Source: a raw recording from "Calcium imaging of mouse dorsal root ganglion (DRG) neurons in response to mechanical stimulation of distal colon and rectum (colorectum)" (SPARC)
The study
The authors harvest mouse colorectum with spinal nerves and attached T12 to S1 DRGs, keep them in 32–34°C Krebs solution, stimulate the colorectum mechanically (distension, mucosal shear) and then chemically, and image the ganglia to characterise responding sensory neurons and map their locations.

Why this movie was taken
It is one of many routine recordings, not selected for its content, and may be uneventful. It shows a live ex vivo T12 DRG of mouse 20200901 (saline group). VGLUT2 sensory neurons express GCaMP6f (brighter when calcium rises); widefield. The file name indicates graded colorectal distension (15 to 60 mmHg); "Lyr2" probably means a second focal layer. Only a small share of a ganglion's neurons serve the colon. Left: fluorescence as deposited, reduced in size. Right: same field, aligned, each spot's rise over baseline relative to its surroundings (black none, white 5%), lightly smoothed in space and time; it hides field-wide changes, and focus shifts, movement or debris can light it up. Rings or crescents during shifts are probably dust. 175 frames, one in 7 of 1225, so brief events can be missed. No time stamps, stimulus onsets or scale; complete recordings of this series last about 30 to 35 s.

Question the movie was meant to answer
Do any neurons in this ganglion change calcium during colorectal distension, and if so where and when?

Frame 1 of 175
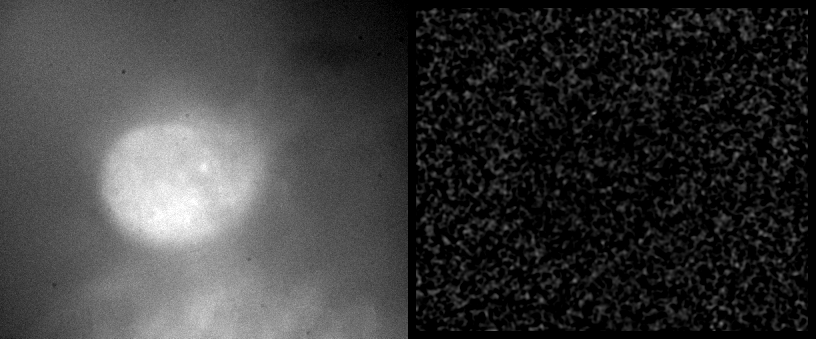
The bright oval is most likely the T12 dorsal root ganglion, a cluster of sensory cell bodies whose peripheral axons reach the body wall and viscera and whose central axons enter the spinal cord. At this thoracolumbar level a small share serve the colorectum, running through the splanchnic nerves. When distension stretches the wall, mechanosensitive endings should depolarise and fire. Spikes that reach the soma open voltage-gated calcium channels, and GCaMP6f in the VGLUT2 neurons brightens within a fraction of a second and fades more slowly. Graded pressure from 15 to 60 mmHg asks which neurons respond and, if their thresholds differ, at what point each is recruited.

At the start the ganglion shows only resting fluorescence: a diffuse glow from many overlapping labelled somata and axons, plus probable autofluorescence. Few if any cell bodies are separable in this focal layer. One small spot toward one side stands out, possibly a bright soma or a fluorescent deposit, and brightness alone does not mean activity. The hazy tissue beside the ganglion may be nerve or connective tissue. The rise-over-baseline map holds only fine speckle with no soma-sized patch, so no neuron is detectably responding yet.

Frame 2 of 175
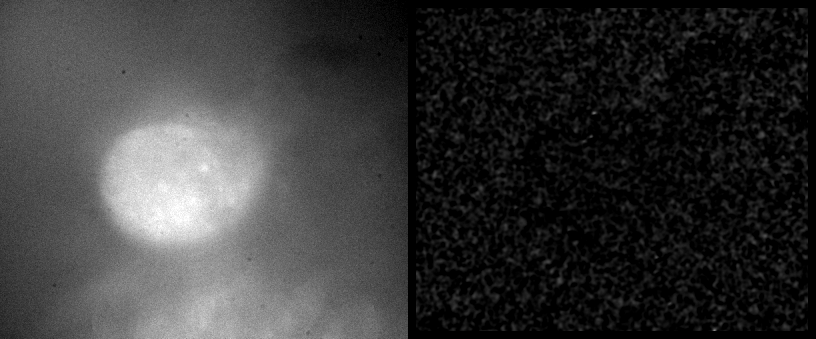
The ganglion stays at rest over this interval. No soma-sized patch rises above baseline, so no VGLUT2 neuron shows a detectable calcium increase. The few pinpoints in the map, at the ganglion's upper margin and just inside it, are much smaller than a cell body and were already present. They coincide with dark specks in the raw image, so they are probably dust that the alignment has displaced rather than firing afferents.

A few compact spots within the ganglion look slightly crisper, including the one noted earlier and a fainter one nearer the centre. They have no matching rise in the map, so a small change in focus or noise explains them better than activity. The colorectum may not be distended yet, or any recruited colonic neurons may lie outside this focal layer. Without a stimulus mark, the quiet cannot separate these possibilities.

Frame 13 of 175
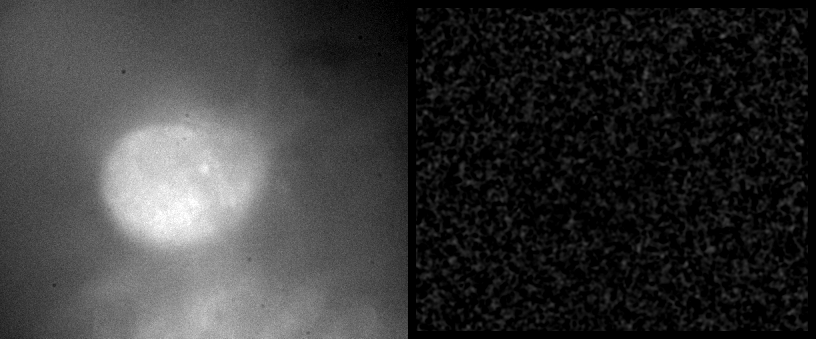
One VGLUT2 neuron in the lower ganglion probably fires briefly while the rest stay near rest. A compact, soma-sized patch brightens by about 3% over its surroundings within a single sampled frame, two frames before the current one, then decays over the next two or three, roughly half a second if the recording lasts about 35 s. A fast rise and slower decay is the shape expected of one GCaMP6f transient from a spike or short burst, and the patch stays in place on the tissue, so slight movement across an uneven glow explains it less well.

About half a second before this, the whole ganglion shifts slightly against the dust specks and stays shifted, which is why the pinpoints near the upper margin fade. A tug passed along the nerve or connective tissue when the colorectum is first distended could do this, and the transient could then be an afferent firing at stretch onset. A single transient after a single movement cannot separate that from spontaneous firing.

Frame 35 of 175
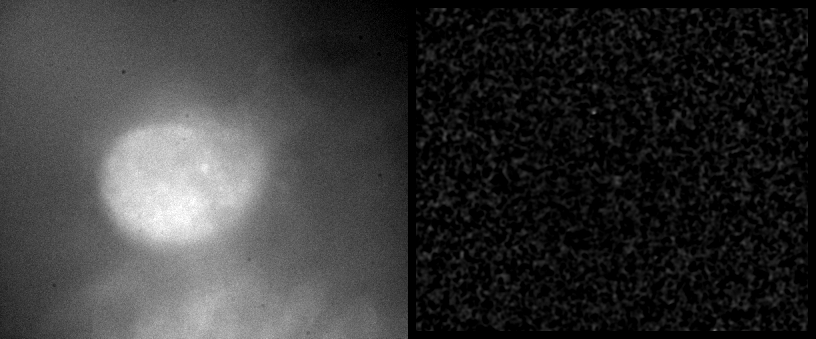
A second VGLUT2 neuron, next to the bright compact spot, appears to hold a weak calcium rise through most of this stretch, roughly four seconds. The patch there is soma-sized, about 1% above its surroundings, clear soon after the last note and still present in the current frame. Overlying glow probably dilutes a larger change in the cell itself. So long a plateau suggests repeated firing or slow calcium entry, since a single GCaMP6f transient would have faded within about a second. The brief transient in the lower ganglion does not return.

The ganglion itself stays displaced for about 25 sampled frames, then slides back to its starting position shortly before the current frame, and the pinpoint at the upper margin reappears as dust realigns. A square, held movement of about five seconds resembles a pressure step; an earlier lumbosacral DRG study with this kind of preparation used five-second steps (PMC6513768). If it was the first, lowest step, the neuron beside the compact spot was active during it, but its calcium does not fall when the ganglion returns, so a link to stretch remains uncertain.

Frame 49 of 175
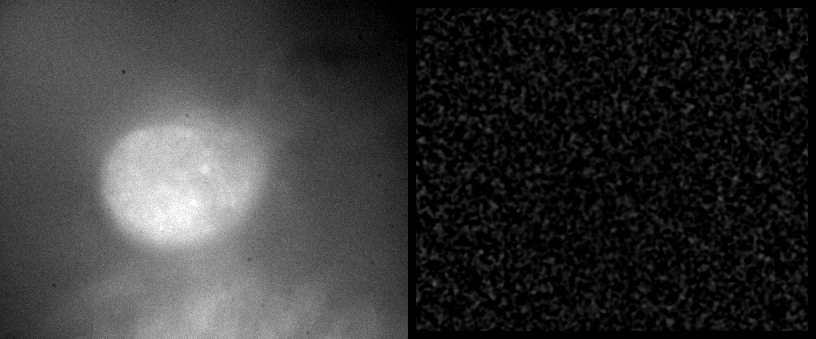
The neuron beside the bright compact spot slowly returns toward rest. Its patch stays above background for about the first second of this interval, then weakens and is close to the speckle by the end, so its calcium was raised for about six seconds in all. No other soma-sized patch stands out.

The ganglion moves again early in the interval, farther than before, and holds its new position. If this is a second, stronger distension, the neuron that was active during the first movement loses its calcium signal instead of firing harder. An afferent coding wall tension should do the opposite, so spontaneous activity, or input from a target other than the distended segment, becomes more plausible for this cell; fast adaptation is less likely, because its signal outlasted the first movement. The pinpoint at the upper margin fades as the ganglion moves, again as dust would.

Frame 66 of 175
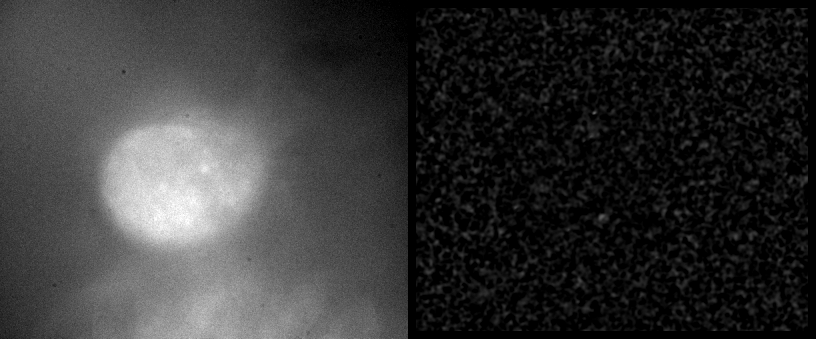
Three VGLUT2 neurons raise their calcium one after another. The first, on the side of the ganglion away from the bright compact spot, climbs within about half a second to roughly 1% above its surroundings and then holds that level to the current frame, varying but never returning to rest. A second, in the lower ganglion, climbs more gradually over about two seconds and is now the sharpest patch. A third, broader and fainter, appears just inside the upper margin, between two dust pinpoints but much larger than either. Lasting, overlapping plateaus in separate cells fit repeated firing better than noise, and the patches keep their places whether the ganglion is displaced or not, so movement does not create them.

The ganglion holds its second displacement until just before the current frame, then slides back. The first neuron lights more than two seconds after that displacement began. If the movement marks a distension step, probably the second pressure, these cells do not fire at its onset, so late recruitment, a slow muscle response to filling and spontaneous firing all remain open.

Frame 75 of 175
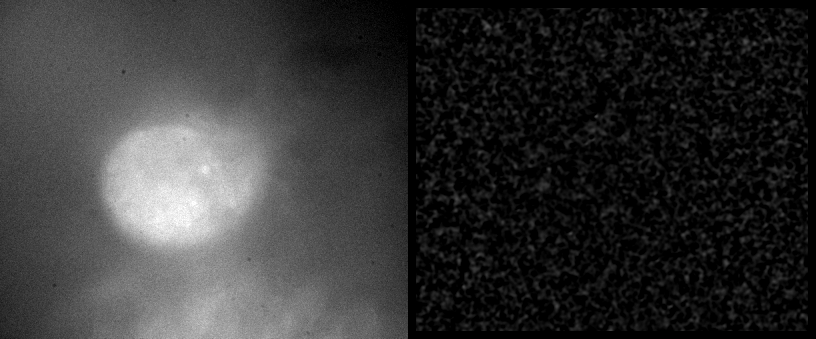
The three VGLUT2 neurons stay active together after the ganglion has slid back to its resting position. The neuron on the side away from the bright compact spot keeps its plateau throughout. The lower one peaks at the start of the interval and falls below half its peak within about a second and a half. The one just inside the upper margin holds its weaker rise to the end. Calcium that stays high or peaks after release is not the pattern expected of an afferent whose firing follows wall tension; delayed discharge, a contraction of gut muscle pulling on the endings, or spontaneous firing could each produce it.

Just before the current frame the ganglion moves again, farther than the second time. If the movements mark rising pressure, this is probably the third step. The lower neuron keeps fading as it begins, while the other two simply continue, so none is newly driven by the change. Flecks beside dark specks near the upper margin still fit dust.

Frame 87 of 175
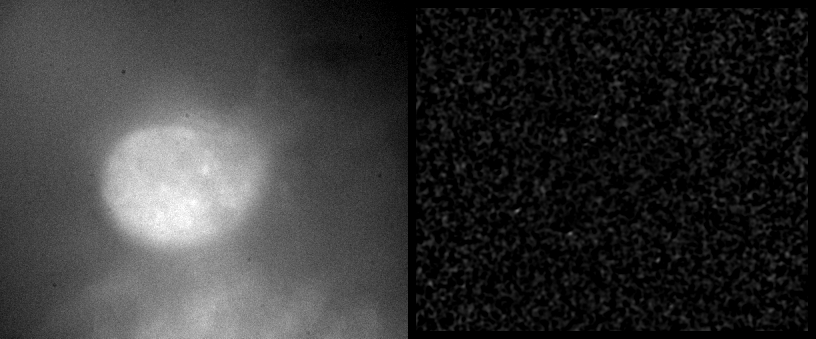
Activity in the ganglion winds down cell by cell while the displacement is held. The VGLUT2 neuron on the side away from the bright compact spot remains raised, a little below its earlier level, and is still just above background at the end. The one inside the upper margin weakens, and the lower one flickers once and returns to rest. If this is a higher pressure step than the last, afferents that code wall tension should be firing harder; instead the calcium signals shrink, which weakens a direct link with stretch for all three.

Two pinpoints light along the ganglion's lower margin and stay, with others at the upper margin and beside a dark speck outside the ganglion. They are far smaller than a cell body and appear as the ganglion is displaced farther against fixed specks, so they are dust, not firing afferents.

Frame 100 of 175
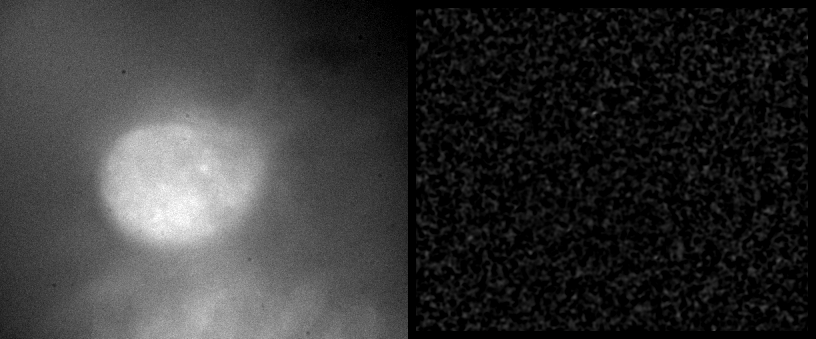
The last of the three active VGLUT2 neurons, on the side away from the bright compact spot, returns to rest early in this interval, after about seven seconds of raised calcium. It falls while the ganglion is still displaced, so its signal ends about a second and a half before the apparent end of this distension step. The one inside the upper margin sinks into the speckle, and no other soma-sized patch appears.

The ganglion then slides back toward its resting position near the end, and the margin pinpoints, which had stayed through most of the interval, fade with it as dust would. In other mouse work, muscular low-threshold stretch endings are scarcer among splanchnic colonic afferents, the type that reaches thoracolumbar ganglia, than among pelvic ones, and muscular-mucosal endings are found only in the pelvic pathway; high-threshold serosal and mesenteric endings are common in the splanchnic pathway (PMC6288476). So silence at low pressure is unsurprising at T12, but strong distension could still recruit cells here.

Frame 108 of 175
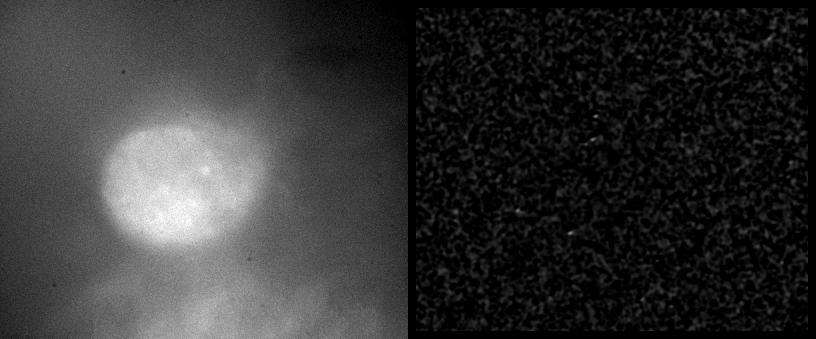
The colorectum is probably being distended again, for the fourth time, while the ganglion's VGLUT2 neurons stay at rest. The ganglion lies near its resting position at first, then moves and holds, in the same direction as before and farther than any earlier time. Repeated, square movements of growing size are what a pull through the nerve or connective tissue would give as colonic pressure rises in steps; steady bath flow would not be expected to grow and pause in that way. The pressure was not recorded here, so this remains an inference.

If it is right, this step should be the strongest, near 60 mmHg, yet none of the previously active neurons brightens in the first half second or so and no new soma-sized patch appears. Pinpoints at the upper and lower margins and a streak outside the ganglion light together with the movement, each much smaller than a soma, so they are displaced dust and tissue edges.

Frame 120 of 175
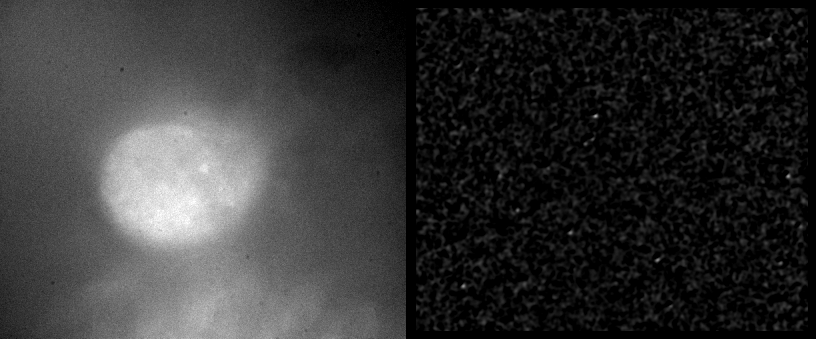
The ganglion's VGLUT2 neurons stay at rest for about two and a half seconds more, although the fourth and strongest movement is still being held. None of the three neurons that were active together brightens again, and no new soma-sized patch rises. High-threshold afferents, if any lie in this focal layer, would be expected to fire under the highest pressure, so their silence here is more informative than quiet at rest.

The pinpoints at the margins persist, and others join them well outside the ganglion, where no sensory cell bodies are expected. From early in the interval the whole field is offset, specks included, and the ganglion sits near its original place in the image, probably because the recording was realigned. Measured against the specks, the ganglion remains displaced for most of the interval, so the pull has not ended and the pinpoints are still dust.

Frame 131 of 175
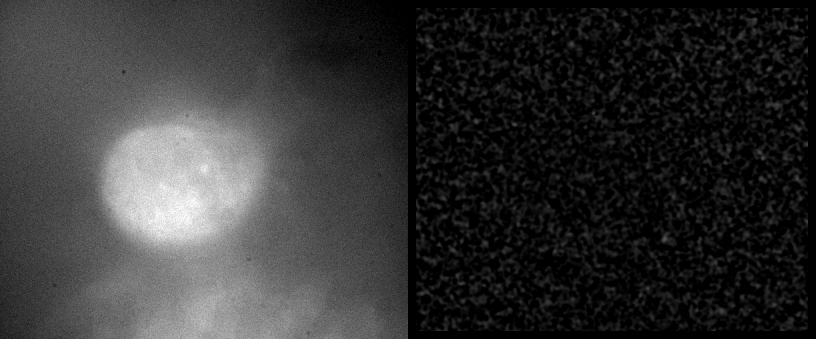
The ganglion's VGLUT2 neurons stay at rest as the fourth movement ends. No soma-sized calcium rise builds within the ganglion while the displacement is held, and none follows as the tissue starts to slide back just before the current frame. The pinpoints at the margins and those well outside the ganglion vanish together at that moment. Independent afferents would not fall silent in step with tissue-free sites, so dust coming back into register explains them.

If the four movements are four pressure steps, the highest pressure ends here without detectable recruitment in this layer, and the neurons active around the middle of the recording did not fire during it. One faint patch appears just beyond the ganglion's lower margin in the last two frames, outside the cell-body region and only slightly above the speckle, so it is not evidence of a responding neuron.

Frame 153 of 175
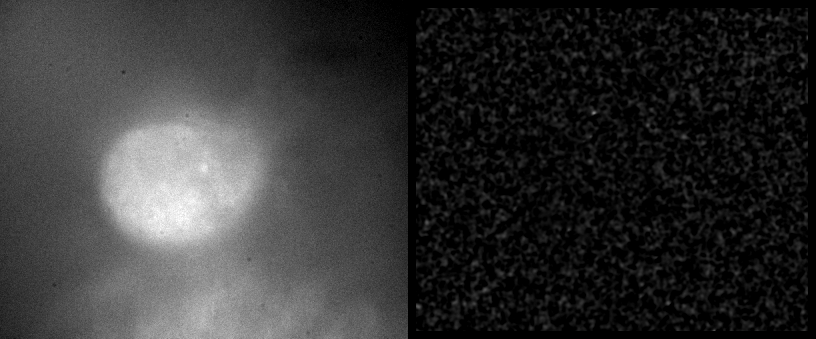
The ganglion's VGLUT2 neurons stay at rest for roughly four more seconds. No soma-sized calcium rise builds in the map, and flicker within the ganglion is no stronger than in the surroundings, where no sensory cell bodies are expected. The faint patch beyond the lower margin sinks back into the speckle at once, so it was probably noise. Only the pinpoint at the upper margin comes and goes beside its dark speck, again fitting dust.

The ganglion finishes sliding back early in the interval and makes no further step. If its movements reported distension, the colorectum is now relaxed, so this quiet is a resting state and says nothing about threshold. It does show that no delayed or rebound discharge follows the strongest step in the cells visible here, unlike the activity that continued after the second movement.

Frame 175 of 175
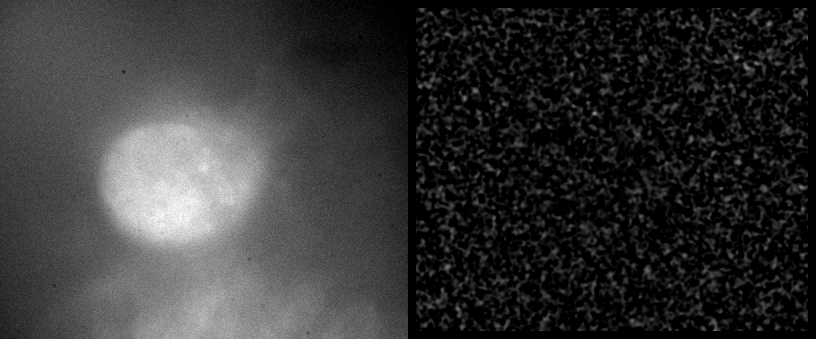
The ganglion's VGLUT2 neurons stay at rest to the end, in tissue that makes no further stepwise movement. No soma-sized calcium rise appears, and none of the earlier active neurons returns. Only the upper-margin pinpoints flicker beside a dark speck, as dust would. In the final frame the speckle strengthens across the whole map, including tissue-free areas; afferents cannot cause that, and smoothing over time probably has fewer frames to average at the end.

This layer therefore held several weakly active neurons: a brief transient early on, one cell raised next to the bright compact spot, and three overlapping cells around the middle of the recording. Their calcium did not follow the ganglion's four movements, rising late in a hold, outlasting releases and staying low during the largest. If those movements report distension steps, none behaves like a tension-coding colonic afferent. Spontaneous firing, or input from other targets, is the simpler reading, though a delayed response to the middle step is not excluded.

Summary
The T12 ganglion holds sensory cell bodies, a minority of which send peripheral axons to the colorectum. Wall stretch should depolarise their endings, and spikes reaching the soma should admit calcium and brighten GCaMP6f. Most VGLUT2 neurons stayed at rest, but five sites showed soma-sized calcium rises of about 1 to 3% over their surroundings. A cell in the lower ganglion fired one brief transient at frames 11 to 13. A cell next to the bright compact spot was raised from about frame 10 to the mid-40s. Three cells then overlapped: one on the side away from the compact spot (frames 54 to about 90), a second cell in the lower ganglion (about 57 to 75, peak 67) and one inside the upper margin (about 62 to the mid-80s). All were quiet afterwards. Meanwhile the ganglion moved in four square steps of growing size, at about frames 8 to 33, 41 to 64, 73 to 97 and 105 to 130, then stayed near rest. If each lasted five seconds, the recording lasts about 35 s. Pinpoints at the margins and outside the ganglion are dust.

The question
Yes, a few neurons change calcium, but none convincingly in response to distension. The four movements probably mark the 15, 30, 45 and 60 mmHg steps: two other mice's recordings show steps at the same frames, and an earlier lumbosacral study of this kind used five-second steps at those pressures (PMC6513768). Against that timing, the brief transient follows the first step's onset by about half a second but never recurs. The cell beside the compact spot outlasts the first step and is quiet in stronger ones. The trio starts late in the second step, persists or peaks after release, fades during the third and is silent in the fourth. Tension-coding afferents should follow each step and rise with pressure. Pressure itself was not recorded; deeper cells, events between sampled frames and slow ganglion-wide changes could be missed.

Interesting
1. Three neurons were active together around the gap between the second and third steps. Chance overlap of spontaneous activity, input from other organs or body wall, delayed discharge or a gut contraction could explain it. Confidence that they are real calcium rises is fairly high; confidence in a cause is low. In a companion recording of this ganglion at another focal layer, with the same steps, the second lower cell's site rose about two seconds earlier and the site beside the compact spot rose in the fourth step instead of the first, which argues against fixed tuning. Repeated trials, unstretched controls and nerve block would test it.

2. The ganglion's movement probably reports distension. Its four steps grow from about 0.5% to over 1% of the ganglion's length, so a mechanical pull from the colorectum is likely; confidence is fairly high, though the fourth step is partly obscured by realignment of the image. The same pull could disturb axons directly. Tracking tissue against recorded pressure would test both.

3. Compact spots stay bright without calcium transients, and resting glow is strongest in the lower ganglion. The spots could be highly expressing somata, calcium-loaded damaged cells or autofluorescent deposits; the glow could reflect labelled-cell density or tissue depth. Confidence in any identity is low. Potassium depolarisation would test for excitable cells, and spectral or confocal imaging for autofluorescence and depth.

